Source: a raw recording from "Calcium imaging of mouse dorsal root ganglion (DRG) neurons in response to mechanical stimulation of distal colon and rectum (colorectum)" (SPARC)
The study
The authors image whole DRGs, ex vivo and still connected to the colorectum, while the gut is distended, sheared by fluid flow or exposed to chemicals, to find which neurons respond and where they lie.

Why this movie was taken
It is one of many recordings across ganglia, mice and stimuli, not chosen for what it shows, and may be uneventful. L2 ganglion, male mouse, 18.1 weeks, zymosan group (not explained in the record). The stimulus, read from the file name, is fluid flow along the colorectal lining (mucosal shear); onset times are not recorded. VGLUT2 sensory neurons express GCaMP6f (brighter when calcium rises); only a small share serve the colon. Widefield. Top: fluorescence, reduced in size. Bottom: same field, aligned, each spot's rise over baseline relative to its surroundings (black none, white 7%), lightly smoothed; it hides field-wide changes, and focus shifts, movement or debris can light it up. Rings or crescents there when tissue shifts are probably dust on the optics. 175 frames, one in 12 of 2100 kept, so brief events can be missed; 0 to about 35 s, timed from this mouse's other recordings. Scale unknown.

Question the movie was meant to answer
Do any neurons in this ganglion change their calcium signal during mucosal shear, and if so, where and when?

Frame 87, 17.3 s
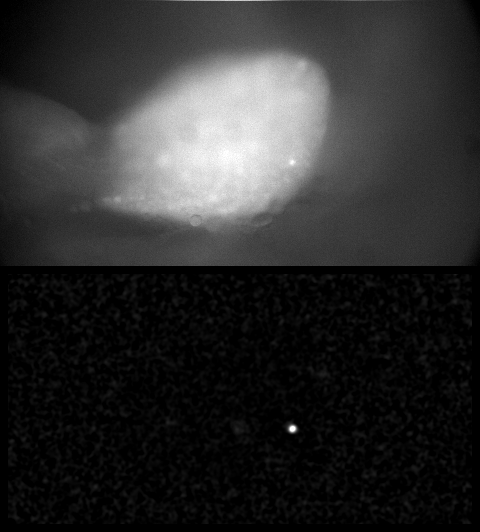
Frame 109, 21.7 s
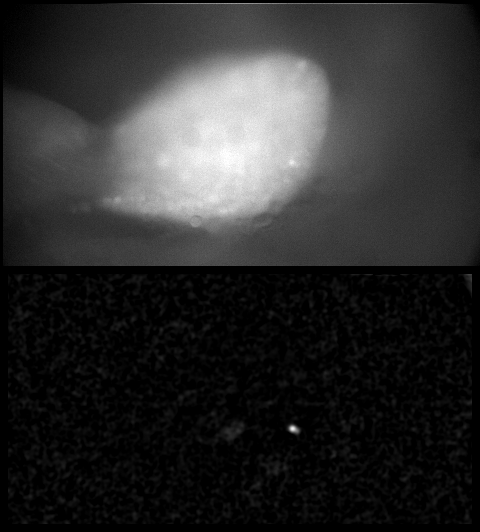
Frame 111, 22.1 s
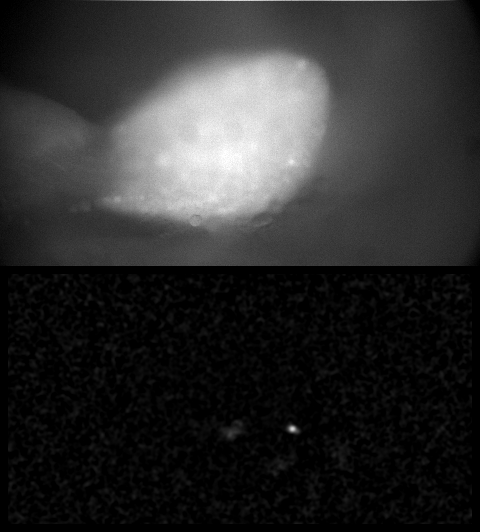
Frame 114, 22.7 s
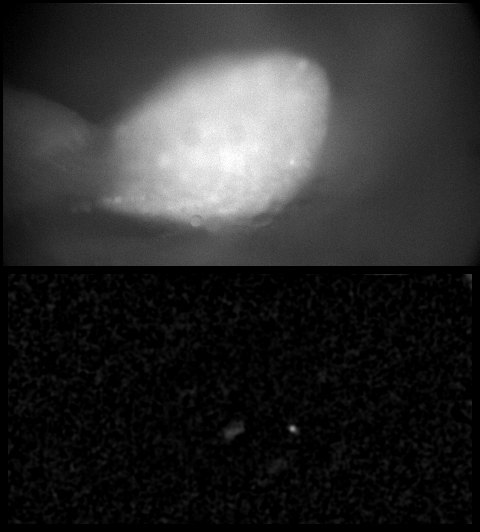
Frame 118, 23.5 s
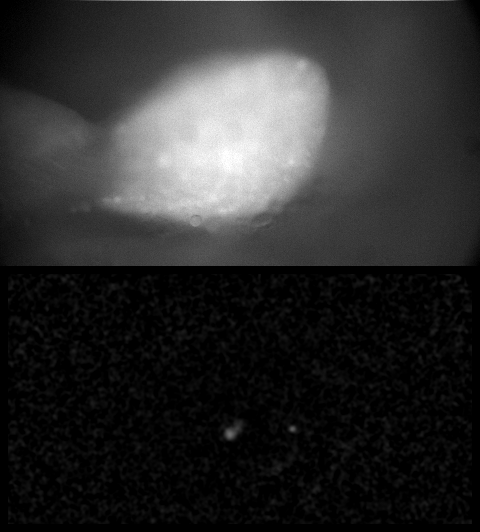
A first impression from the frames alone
A touching neighbour fires late in the plateau, and both decline together. Seen: a lobe grows beside the flank soma from about 18.1 s, peaks at 19.9 s with its own point in the fluorescence image, and the plateau of the first soma breaks at about 20.3 s. The core stays in place and no brighter while the lobe rises, which argues against motion or scattered light. Known: gap-junction coupling between DRG neurons, directly or through satellite glia, increases in inflammation models, and this mouse is in a zymosan group. Inference: a long discharge may recruit a coupled or chemically cross-depolarised neighbour, and the neighbour's peak may mark the end of the first cell's firing. Shared input or coincidence explains it equally well.

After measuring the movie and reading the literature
Touching sensory neuron fires late beside active neighbour
Once in one recording, a nerve cell in a mouse sensory ganglion lit up briefly beside a touching cell that had been active for ten seconds, just before the first began to fade; whether one drove the other cannot be told, and shared input or chance explains it at least as well.

What could not be tested comes first: no stimulation of single cells, no blocker, no stimulus times, no usable saline control, and one event only. Cause is therefore open.

The event itself is real. A small neuron near the ganglion's flank brightens at about 10 s and stays bright for ten seconds. Late in that plateau a second, soma-sized source appears about 5 px away on the margin side. Unmixing the fluorescence shows it silent until about 18 s, stepping up at 18.5 s and peaking at 19.9 s, while the first cell gets no brighter. Rotating the template round the core finds it only on that side, and no shift or brightness jump accompanies it. The first cell's centre is clipped by the 8-bit image, but its unclipped wings give the same plateau.

The first cell begins to fall at 20.1 s (19.8-20.3), just after its neighbour peaks. After that they part: the neighbour halves by 21.3 s, the first cell by 22.3 s. So they start to decline together but do not decline alike.

Does one recruit the other? Against it, the first cell's 4.6 s transient and its first eight seconds of plateau leave the neighbour silent. Among four other movies of this ganglion the pair recurs in none, though only one is a fair test: there a soma at the same position is strongly active for 15.5 s without the lobe, in a fit that picks up an injected lobe of 20 units against a core of about 300. That it is the same cell is inferred from registration. A distant cell also fires near the neighbour's onset, and 12-19% of random layouts contain a touching pair.

In favour of a link or common drive, the two traces' fast fluctuations correlate at +0.63 while both are active (10 frames), slightly above any window when the neighbour was silent. The timing match has a chance of about 3% for one random peak and 16% for any of six, chosen after the fact. Another close pair co-fires in the distension movie. No common switch-off is seen in other cells.

I favour shared or sequential input, or coincidence, over coupling, without being able to decide. The parts of the source paper read describe no coupling. The nearest paper opened reports simultaneous clustered firing of adjacent neurons after nerve injury; glial coupling and cross-excitation are also in print. What remains new is one anecdotal pair with a late partner.

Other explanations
1. Gap-junction coupling, directly or through satellite glia: about 10%. For: more glial coupling in colonic inflammation, r = +0.63 while both are active. Against: about 8 s delay, no recruitment by the 4.6 s transient or in Lyr1_2d.
2. Slow chemical cross-depolarisation: about 10%. For: late onset fits slow build-up. Against: Lyr1_2d, with a longer discharge and no lobe; the lobe halves while the core is still at about 70% of its plateau.
3. Neighbour's peak ends the first cell's firing: below 5%; a single sequence, no test possible.
4. Motion, focus or scatter: below 3%; fixed core, one-sided source, no shift or brightness event.
5. Display saturation: below 3%; clipping is real but wings agree.
6. Second part of the same neuron: about 2%; soma-sized, different waveform.

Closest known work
Nearest opened: PMC12140901 (passages): simultaneous clustered firing of adjacent DRG neurons after nerve injury, also ex vivo (average 10.5 neurons per evoked cluster); same: adjacent neurons active together in calcium imaging; differs: nerve injury, vessel movement, many cells, simultaneous. What is left as new is one anecdotal pair with a late partner in a gut preparation.
PMC4602093 (passages): colonic inflammation raises gap-junction coupling among satellite glia; proposes calcium waves to neighbours; differs: no paired neuron recording like this.
PMC4549732 (passages): summarises cross-excitation between neighbouring somata, said to be chemical; differs: nerve entrapment and behaviour.
PMC6513768 (passages): same kind of preparation, L5-S1; afferent classes and positions, no coupling in passages seen.
PMC5017920 (Kim 2016, coupled activation): not in the open collection; known only by title from a reference list, not tested.

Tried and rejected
First Lyr1_2d unmix of the fluorescence panel failed (tissue moves); replaced by a residual test, then a two-source fit with injected lobes. Lagged-copy search: best r 0.78 at 77 frames, matching the core's earlier transient, not coupling. Fluctuation correlation of -0.24 in frames 57-92 withdrawn as evidence because the lobe was silent. Stimulus-off could not be read from motion, which persists to the end. Saline movie unusable for pair counts. An earlier statement that the lobe shuts off while the core is above half was too strong: it applies to the lobe's half-level, not its end.

